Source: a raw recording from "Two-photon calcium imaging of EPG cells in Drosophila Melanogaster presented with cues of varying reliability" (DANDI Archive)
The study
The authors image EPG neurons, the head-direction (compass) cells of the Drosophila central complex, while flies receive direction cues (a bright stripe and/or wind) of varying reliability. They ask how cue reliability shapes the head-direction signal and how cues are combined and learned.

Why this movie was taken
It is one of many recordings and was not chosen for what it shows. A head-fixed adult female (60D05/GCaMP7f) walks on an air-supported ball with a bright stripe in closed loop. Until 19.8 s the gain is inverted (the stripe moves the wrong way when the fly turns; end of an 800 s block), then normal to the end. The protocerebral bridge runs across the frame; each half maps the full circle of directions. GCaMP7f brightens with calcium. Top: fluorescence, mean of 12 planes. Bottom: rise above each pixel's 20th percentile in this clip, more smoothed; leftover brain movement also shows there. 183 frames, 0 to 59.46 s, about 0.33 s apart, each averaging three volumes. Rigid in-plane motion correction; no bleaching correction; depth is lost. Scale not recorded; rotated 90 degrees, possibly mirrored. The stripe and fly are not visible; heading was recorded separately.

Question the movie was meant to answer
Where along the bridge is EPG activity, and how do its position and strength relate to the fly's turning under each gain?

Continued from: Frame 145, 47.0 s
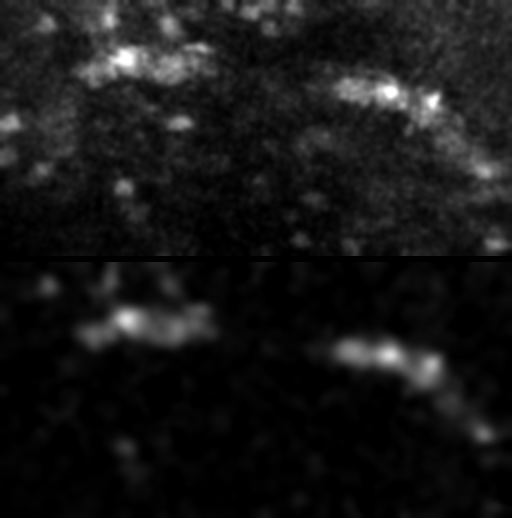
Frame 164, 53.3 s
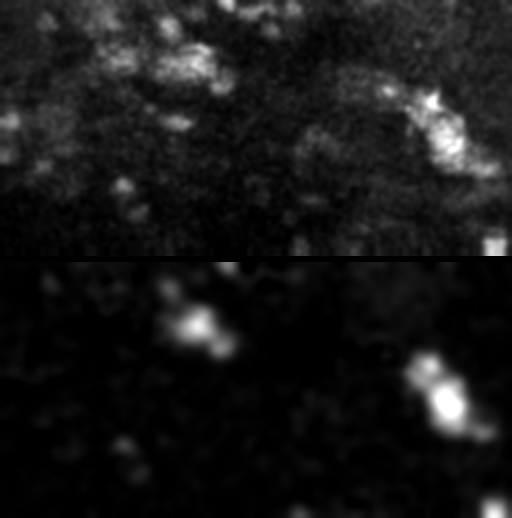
The compass keeps swinging between the broad-bump heading and the sharp-bump side, then ends further outward. By 48.3 s the EPG bump has moved more than one glomerulus, outward down one lateral limb and toward the midline in the opposite half, and tightened. By 49.7 s it is back near its 47.0 s position and flat again. It swings outward by 50.3 to 50.6 s, partly returns by 51.3 s, goes out at 51.9 s and is back once more at 52.6 s. By 53.3 s it has jumped about two glomeruli: the lateral copy is strong and compact, inner glomeruli have dimmed, and the other copy has gained its next medial glomerulus. Opposing turns probably drive this, too quick for heading samples 1.5 s apart to resolve.

Each return to the 47.0 s heading restored the same flat, weak profile, strengthening the link between heading and width, although walking remains unmeasured. A spot at the frame edge, probably a cell body, brightens late in the interval. It could be an EPG soma tuned to outward bump positions or brain movement, which could affect brightness at 53.3 s but hardly the matched shift.

The outermost tip stayed active through both broad and sharper states, so the bump's own breadth or inhibition is unlikely to explain it alone; a separate cell type remains plausible.

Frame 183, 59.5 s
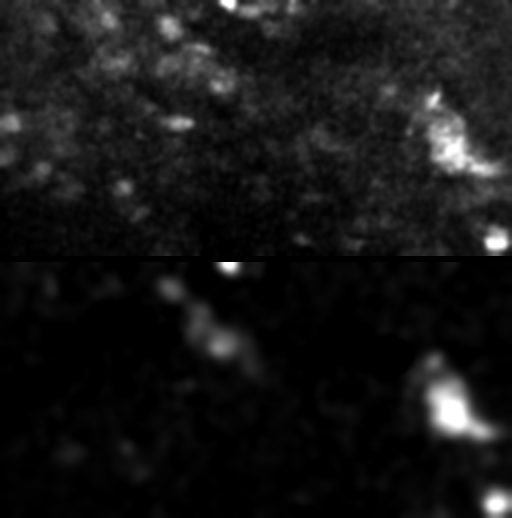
The compass keeps rocking between the two headings, then ends the movie at the outermost position since normal gain began. By 54.2 s the EPG bump has moved about one glomerulus, inward along the lateral limb and outward from the midline in the opposite half, where it holds and stays broad to 55.2 s. It snaps back sharp by 56.2 s, returns inward by 57.5 s, tightens slightly by 58.5 s and steps outward again by 59.5 s. Alternating turns engaging opposite shift neurons remain the likely driver.

At 59.5 s the lateral copy is very strong while its medial partner is dim and spread out, as it was at 11.4 s when the bump sat at nearly the same place. Brightness in one half is therefore an unsafe measure of bump strength, which weakens the link between heading and sharpness.

The edge spot is bright after the outward steps near 53.3, 55.9 and 59.5 s and dims over the next second or two when the bump moves inward. That favours an EPG cell body tuned to outward bump positions over brain movement.

Under normal gain the bump never made the large early sweeps, but these stopped before the switch, so gain alone cannot explain the calm. The fly's recorded turns were also smaller by then.

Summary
EPG neurons encode heading as one activity bump on the ellipsoid body ring, copied into each half of the bridge. From other work, local excitation and broad inhibition sustain it, shift neurons rotate it during turns, and plastic ring-neuron synapses tie it to landmarks.

Under inverted gain, the bump swept far and reversed often from 0 to about 12 s. These were probably excursions out and back rather than full circles, since the recorded heading turned only 70 to 100 degrees at a time. The bump also held still, once while waning (7.2 to 9.1 s) and once narrow and strong (15.4 to 16.7 s). It stepped by about a glomerulus near 17 to 18 s and crossed the 19.8 s switch without jumping. It then rocked by one to two glomeruli, often alternating between a broad, weak state and a narrow, strong one. From 18.3 to 37.6 s it was displaced by nearly four glomeruli (about 165 degrees) while the heading changed by about 140 degrees. It ended far out on one lateral limb (59.5 s).

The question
Largely answered for this fly. The location is clear: two copies about half a bridge apart, shifting together (18.3, 37.6 and 59.5 s). Routes of the fast early movements stay ambiguous, and copies are broad or weak at 0.0 and 9.8 s.

The picture cannot show turning, but the separately recorded heading, sampled every 1.5 s, can be compared with the bump. Under normal gain the bump followed it closely: about 1.1 degrees per degree turned, correlation 0.97 in size, with a nearly constant offset. Under inverted gain there were two regimes. To about 12 s the bump moved with the opposite sign, the sign expected if the inverted stripe led it. From about 13.5 s it already moved with the normal-gain sign, so self-motion probably led it while the stripe ran the wrong way. This rests on few turns, and the later regime on only five samples.

Strength did not follow gain or bump speed simply. The bump waned when the heading was constant (7.5 to 9.0 s), and dimmed similarly in another fly that stopped turning, yet stayed strong at 15.4 to 16.7 s. The sharpest late peaks exceed the display range. A gain effect is unresolved: one switch, and the bump calmed before it.

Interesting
1. The takeover from stripe to self-motion seems to precede the switch, and the bump-heading offset changed little across it (about 231 degrees before, 245 to 252 after). The compass may have stopped trusting a conflicting stripe. Confidence is low to moderate. Another fly (rec_15981909) also moved with the stripe-led sign under inverted gain; the remaining flies were unclear. Test: full-rate heading and stripe angle over the whole inverted block.

2. After the switch, bump width followed bump position: about 2.7 glomeruli near the 36.3 and 47.0 s heading, about 1.6 to 1.7 near 35.0 and 37.6 s, with little relation to bump speed. Yet a bump at nearly the same place before the switch (16.0 to 17.0 s) was only about 1.4 wide, so unequal labelling alone is unlikely. The stripe would have been elsewhere then, so ring-neuron input could set width. Confidence is low to moderate; walking is unmeasured. Test: offset the stripe at fixed heading.

3. The outermost tip of one limb, faint from about 35 s and brighter from 44 s, stayed active as the bump moved away. EPGt neurons fill the outermost glomerulus and receive few ring-neuron inputs (PMC9477501), so they are candidates if this line labels them. Confidence is low. Test: unmerged planes and a cell-type-specific driver.

4. A spot at the frame edge, probably a cell body, follows outward bump positions with a lag of a few seconds. That explains why it is still fairly bright at 9.8 s and dim at 37.6 s. Confidence is moderate. Test: the same comparison in single planes, controlling for brain motion.

